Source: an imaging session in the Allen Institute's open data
# Inhibitory cells that tell twin gratings apart

Inhibitory neurons in mouse visual cortex are usually described as broadly tuned cells that report how busy their neighbourhood is. In this mouse, at the opening stage of training, a minority did something far more exact. Shown four stationary gratings, about one cell in twenty answered mainly to one. These cells stayed active for as long as it remained on the screen, and they largely ignored a second grating with the very same orientation.

Milder preferences were common and oddly lopsided. Of 587 cells, 226 told two horizontal gratings apart, but only 8 told two vertical gratings apart. The selective cells lay mostly in the deeper planes. Many cells also marked every change of picture, some were held down by the gratings, and most rose and fell with small movements of the body.

## The circuit and the experiment

The upper layers of primary visual cortex hold several families of inhibitory cell. Parvalbumin (PV) cells pool input from many nearby excitatory neurons. Somatostatin (SST) cells inhibit dendrites and tend to be more sharply tuned. VIP cells mainly inhibit SST cells, and further types, including Lamp5 and Sncg cells, are common near the surface. This mouse, a six-month-old male, made the calcium indicator jGCaMP8s under a driver shared by all these families. The recording does not say which cell belongs to which.

Eight planes, 40 to 300 µm deep, were imaged about 11 times a second. The label also filled bright, bushy patches that looked like astrocytes. Everything in or beside those patches was set aside, leaving 587 presumed inhibitory cell bodies. Activity is given as percent fluorescence above baseline, and differences as percentage points.

The session was the 15-minute introduction to a change-detection task. In the published protocol, a stationary grating fills the screen and turns by 90 degrees from time to time, and each turn brings free water (Garrett et al., 2020). Here there were 121 changes, typically 7 seconds apart, among gratings at 0, 90, 180 and 270 degrees. Following the usual convention, I call 0 and 180 vertical and 90 and 270 horizontal. Each grating thus had a twin, turned through half a circle. Twins share an orientation and presumably differ only in where the light and dark stripes fall, though the pictures themselves were not available. The logged change times ran about one second late, and times here allow for that.

The mouse ran at first and did not lick for water until after the seventh drop. Having slowed down, it licked within a second of the water on 91 of the remaining 114 changes. Licking in the two seconds before a change fell from 1.3 to 0.4 licks per second between the first and last thirds of those trials. Responses did not get faster, staying near half a second after the change. The mouse may have been learning when not to lick, or simply growing less thirsty. Because water always came with a change, its behaviour does not show that it was using the picture.

## 1. Some inhibitory cells answer to one grating out of four

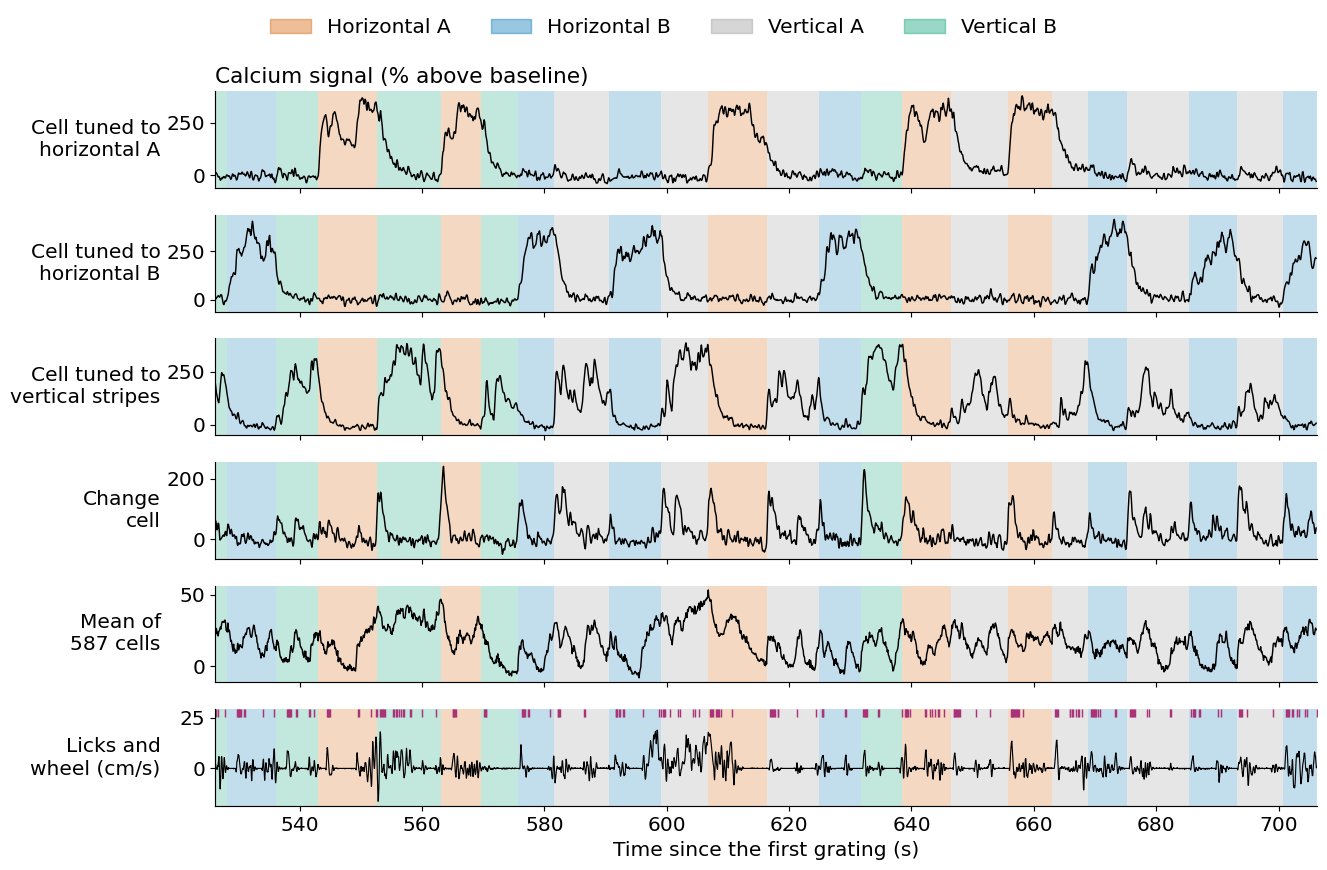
The top two cells in the figure are the clearest cases. Several seconds into its preferred grating, the first stood on average 275% above baseline, against less than 10% for each of the other three. The second reached 291% for the other horizontal grating and likewise stayed below 10% for the rest.

These are the extreme end of a continuum. Between 3.5 and 5.5 seconds after a change, the identity of the grating had a detectable effect on 344 cells (59%). It explained more than a quarter of the trial-to-trial variation in 85 cells (14%), which I call strongly tuned, and more than half in 24. For the median cell it explained only 9%. About 30 strongly tuned cells (5% of all) gave one grating at least three times the signal of any other.

In all, 226 cells (39%) distinguished the horizontal twins. The population identified the twin on all 60 horizontal showings, each judged from other trials. Behaviour does not account for this: allowing for movement, licking, elapsed time and shared activity raised the count to 286. Nor does stray light from the surrounding mesh of fibres, whose signal barely differed between a cell's preferred grating and its twin.

The likely explanation is sensitivity to spatial phase, meaning the position of the stripes. A cell that wants light above and dark below could be driven by one twin and silenced by the other. That is unexpected here, because PV and VIP cells in anaesthetized mice often respond to light and dark in overlapping regions (Mesik et al., 2015), and most inhibitory families are only weakly tuned for orientation (Bugeon et al., 2022). My guess is that the sharpest cells are dominated by a few excitatory inputs with matching receptive fields. A threshold in the calcium signal could also make their tuning look sharper than their spiking is.

## 2. Horizontal twins are told apart far more reliably than vertical ones

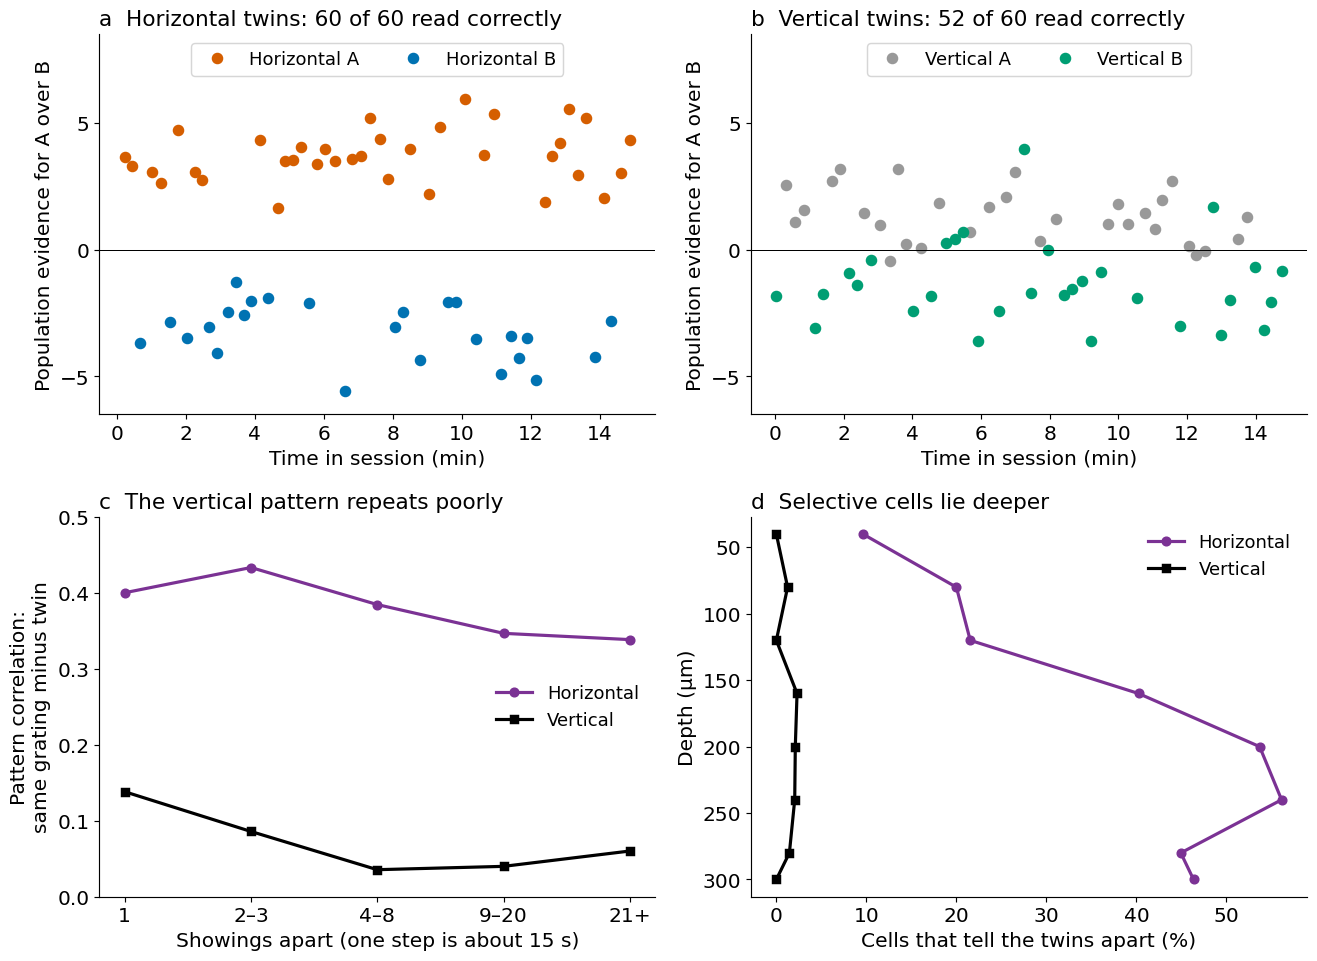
Only 8 cells (1.4%) distinguished the vertical twins, or 19 after allowing for behaviour and shared activity. Vertical stripes were not a weak stimulus: 150 cells preferred vertical to horizontal, and just 60 preferred the reverse. Yet 39 of those 60 horizontal cells cared which twin was showing, against 4 of the 150 vertical cells.

Information about the vertical twins was present but unsteady. Taken together, the cells named the right one on 52 of 60 showings, well above chance but with slimmer margins (panels a and b). Which horizontal twin each cell favoured carried over from the first half of the session to the second, with a correlation across cells of 0.75. For the vertical twins it was 0.10, though about 0.4 for activity one second after the change.

Panel c shows how much more a grating's activity pattern resembled its own repeats than it resembled its twin. For horizontal gratings this advantage in correlation was 0.42 between showings less than about 45 seconds apart, and 0.35 at longer gaps. For vertical gratings it began at 0.11 and halved to 0.05.

The most economical explanation lies in the eye. Head-fixed mice make mainly horizontal eye movements, averaging 10 to 20 degrees, when they try to turn their heads (Meyer et al., 2020). A stripe in the published task is about 12 degrees wide. A sideways shift of gaze leaves horizontal stripes where they were on the retina, but it can turn one vertical twin into the other. Vertical-preferring cells could then be just as exact as their neighbours while looking unreliable from outside.

This remains a guess, since eye position was not available, and one test was inconclusive. If body movements bring gaze shifts, they should disturb the circuit more under vertical stripes. They did so only slightly and not convincingly: activity patterns before and after a small wheel movement correlated at 0.57 under vertical stripes and 0.61 under horizontal ones. It is also possible that the vertical twins simply differed less within this patch of the visual field.

## 3. Deeper cells are more selective, while the surface follows movement more closely

Cells that distinguished the horizontal twins made up 10% of those at 40 µm and 56% of those at 240 µm (panel d). Pooled, they were 18% of the 197 cells at 40 to 120 µm and 49% of the 390 deeper cells. Poor signal near the surface is not the reason. Among the third of cells with the cleanest signals, the gap widened to 15% against 58%.

Coupling to movement ran the other way. The median correlation with wheel movement was 0.28 in the upper three planes and 0.17 below them.

Cells favouring the two twins were intermingled. Selective cells within 50 µm of each other, measured along the cortical surface, shared a preference 57% of the time, the chance rate given that one twin was more popular. The surrounding fibres did show a faint gradient of preference across the field, but position explained only 1% of the differences among cells. The preference therefore seems to belong mostly to each cell's own inputs.

The depth difference probably reflects a changing mix of cell types and inputs. Cells in and near layer 1 sit among long-range and neuromodulatory fibres, whereas deeper cells are surrounded by visually tuned excitatory neurons.

## 4. Tuned cells hold the present picture and keep little of the last

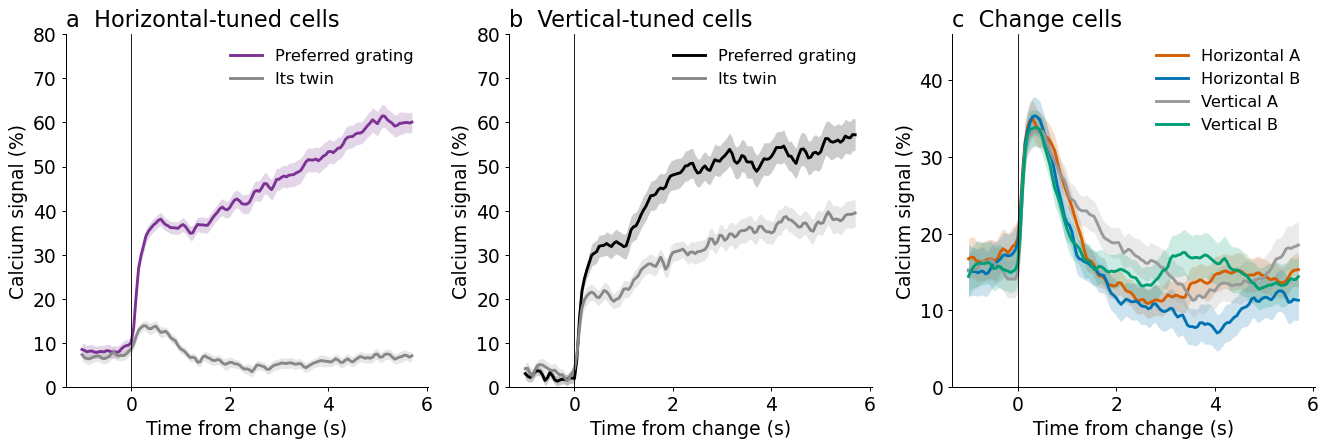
A motionless picture might be expected to fade from the cortex. In the strongly tuned cells it did not. Measured on trials not used to choose them, horizontal-tuned cells averaged 37% one second after their grating appeared and 59% after five seconds (panel a; shading shows standard errors). The twin left them at 7%. The signal grew on 55 of 60 showings, and on the 11 longest it was still 62% after eight seconds. Vertical-tuned cells levelled off near 54% for their preferred grating and 37% for its twin (panel b).

The persistence is firmer than the growth. Once a preferred grating vanished, the signal decayed with a time constant of about one second, so a plateau lasting eight seconds needs continued drive. But firing estimated from the fluorescence showed an opening burst followed by a gently rising plateau, at about half the burst's height. Growth was also largest on trials when untuned cells were climbing too (correlation 0.74), although it survived on the stillest third of trials, going from 35% to 52%.

PV and VIP cells are known to build up their responses during ten seconds of a high-contrast drifting grating (Heintz et al., 2022). The climb here may combine such sensitization with slow calcium accumulation and shifts in arousal.

Earlier gratings left little mark. Horizontal-tuned cells opened at 34% if the same grating had been shown two steps earlier and at 32% if its twin had. The previous horizontal grating could still be identified from fluorescence three seconds after it had gone, on 97% of trials. From estimated firing that figure was about 75%, and it fell to chance after four seconds, so much of this brief apparent memory is probably lingering calcium.

## 5. Most cells signal a change, and a fifth do so for every grating

A change of grating briefly excited 353 cells (60%) and lowered 19. A core of 123 cells (21%) responded to each of the four gratings (panel c). These change cells peaked 19 points above their prior level about 0.35 seconds after the change and lost half of that by one second. They occurred at every depth and were not a class apart. Fewer than one in ten were strongly tuned, but about 40% went on to distinguish the horizontal twins, the same share as among all cells.

Their response appears to be visual. The population began to rise about a tenth of a second before the water was released. The change cells responded as strongly on the first six changes, when the mouse was running and not licking (19 points, averaged over the first half second), as over the whole session (17 points). They showed no clear decline over 15 minutes and did not care how long the previous grating had lasted. Such cells probably pool excitatory neurons with many different preferences, so that any new picture recruits some of their inputs.

A lull followed. Between 2 and 3.5 seconds after a change, 151 cells (26%) sat below their earlier level and only 3 sat above it. It is tempting to call this suppression by reward, but its depth was unrelated to the number of licks. It was deeper when the mouse kept still, and in untuned cells it was deeper under horizontal stripes than vertical ones (7 points against 2). A pause in movement and a loss of visual drive are the better candidates.

## 6. A fidget lifts most cells, and tuned cells most under their own grating

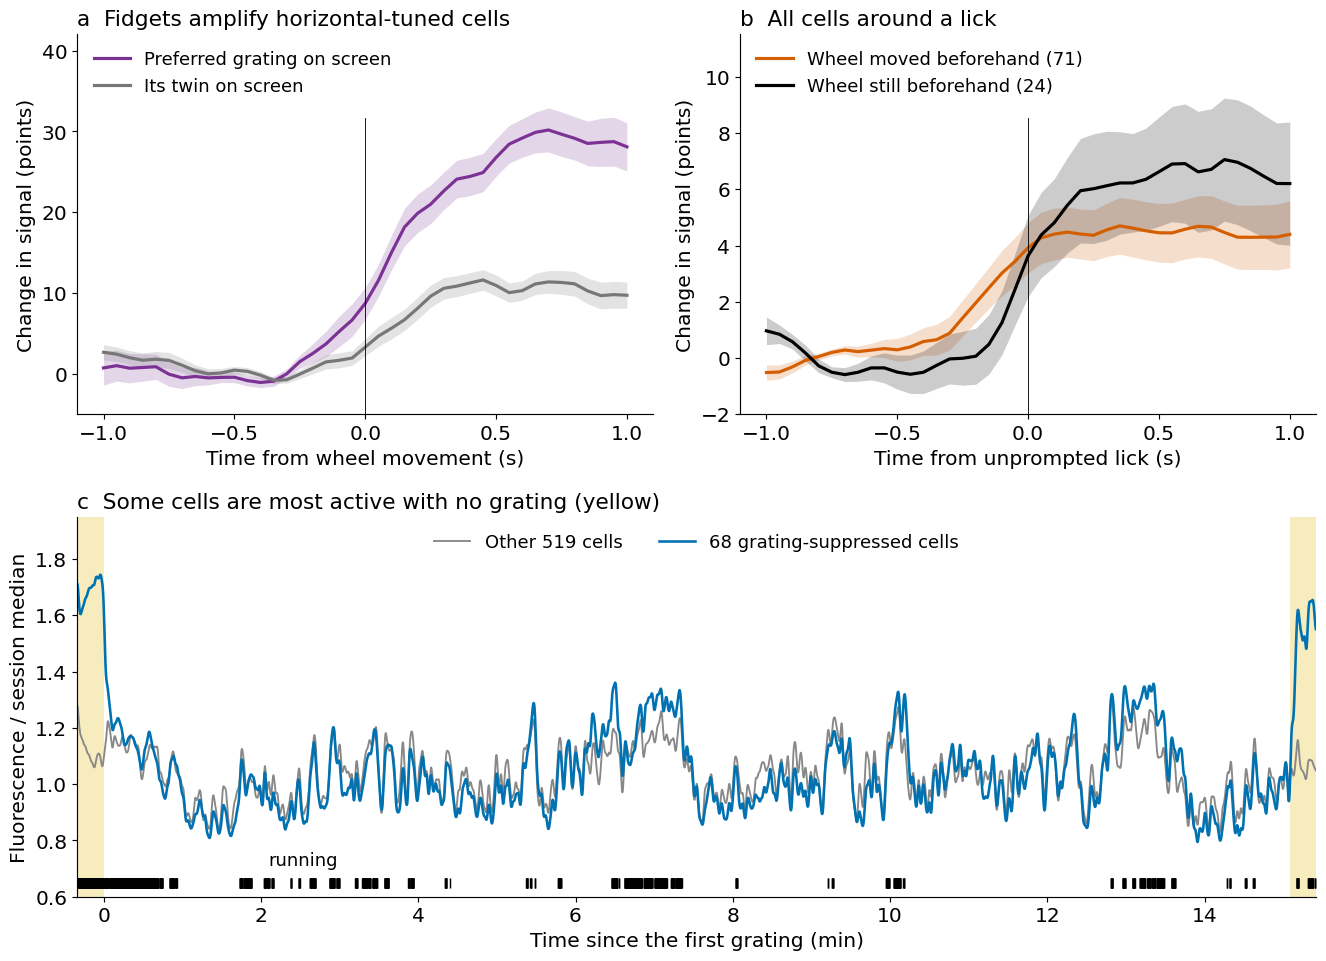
The mouse ran for only 16% of the time, but it often nudged the wheel. On 91 occasions it did so after a pause, well away from any change, typically moving about 2 cm. These fidgets raised activity in 478 cells (81%) and lowered it in 9. The average rise was 10 points, about as much as a change of grating evoked from the same stillness, and it brought the population back to its session average. When the mouse stayed still instead, activity sank by 6 points over the same interval. Nearly nine in ten fidgets came with licking, but the dozen without it raised activity at least as much.

The lift depended on what a cell was seeing. Strongly tuned horizontal cells gained 27 points when their preferred grating was on the screen and 11 when its twin was (panel a). Movement therefore seems to strengthen the report of the picture as well as adding a common signal, although a threshold in the calcium signal could exaggerate this. Shifting tissue is an unlikely cause, since it would not raise nearly all cells together, and the astrocyte-like patches rose by only about 2 points.

Running is known to increase the activity of PV, SST and VIP cells during visual stimulation (Pakan et al., 2016). Here a shuffle was enough. Arousal signals such as acetylcholine, along with stronger drive from local excitatory cells, are plausible causes. Small eye movements that refresh the image could contribute.

The cells also stirred just before a lick. Ahead of 95 unprompted bouts of licking, the population began to rise about 0.3 seconds before the tongue touched the spout, and 112 cells (19%) rose reliably. The average effect was only 2 points, and the wheel was usually moving already. On the 24 bouts with a still wheel beforehand it began later and was not reliable before contact (panel b). After a change, neither the prior level of activity nor the size of the early response predicted how soon the mouse licked. The early rise looks more like the start of a body movement than a decision.

## 7. About one cell in nine is held down by the gratings

For 20 seconds at each end of the session there was no grating, and the screen was presumably blank. In both periods, 68 cells (12%) were clearly more active than during the neighbouring gratings (panel c). The median cell in this group was 36% brighter before the gratings began and 51% brighter after they ended. Among the remaining cells the median difference was under 5%. Mid-session stretches standing in for the final blank typically yielded 3 such cells, and never more than 39.

The mouse moved more in both blanks than during the neighbouring gratings, running fast in the first and in short bursts in the second. Movement alone falls short, however. Running during gratings lifted these cells to about 1.2 times their usual brightness, while the blanks lifted them to 1.5 to 1.7 times. One horizontal grating held the group at 6% above baseline, whereas the other three allowed 17 to 18%. Other cells dipped under that grating too, though less, and part of the gap reflects a stiller mouse.

Other work offers two candidates. VIP cells are suppressed by high-contrast gratings, in a pattern complementary to SST cells (Millman et al., 2020), and Sncg cells are increasingly suppressed as gratings get larger (Bugeon et al., 2022). Steady inhibition from the sustained, tuned cells described above would be a natural source. That connection is a guess, and the finding rests on just two blank periods.

## What this session adds

At the opening stage of training, the inhibitory population in this mouse already carried a brief signal that something had changed, a lasting signal of which grating was on the screen, and a broad signal of the body's movement. The lasting signal was finer than the task requires, since both twins earn the same water. If these cells inhibit their targets as selectively as they respond, a stationary scene sets up its own stable pattern of inhibition for many seconds.

This is one mouse and one session, with no gaze data and no confirmed cell identities. Because the label appears to have reached some glia, some of the sharpest cells could also be stray excitatory neurons. Molecular identification of those cells and a measurement of eye position would test the two main surprises directly.

## Sources

Bugeon et al., 2022, Nature (PMC9279161). Garrett et al., 2020, eLife (PMC7043888). Heintz et al., 2022, Nature Communications (PMC8873261). Mesik et al., 2015, Frontiers in Neural Circuits (PMC4460767). Meyer et al., 2020, Current Biology (PMC7284311). Millman et al., 2020, eLife (PMC7591255). Pakan et al., 2016, eLife (PMC5030095).

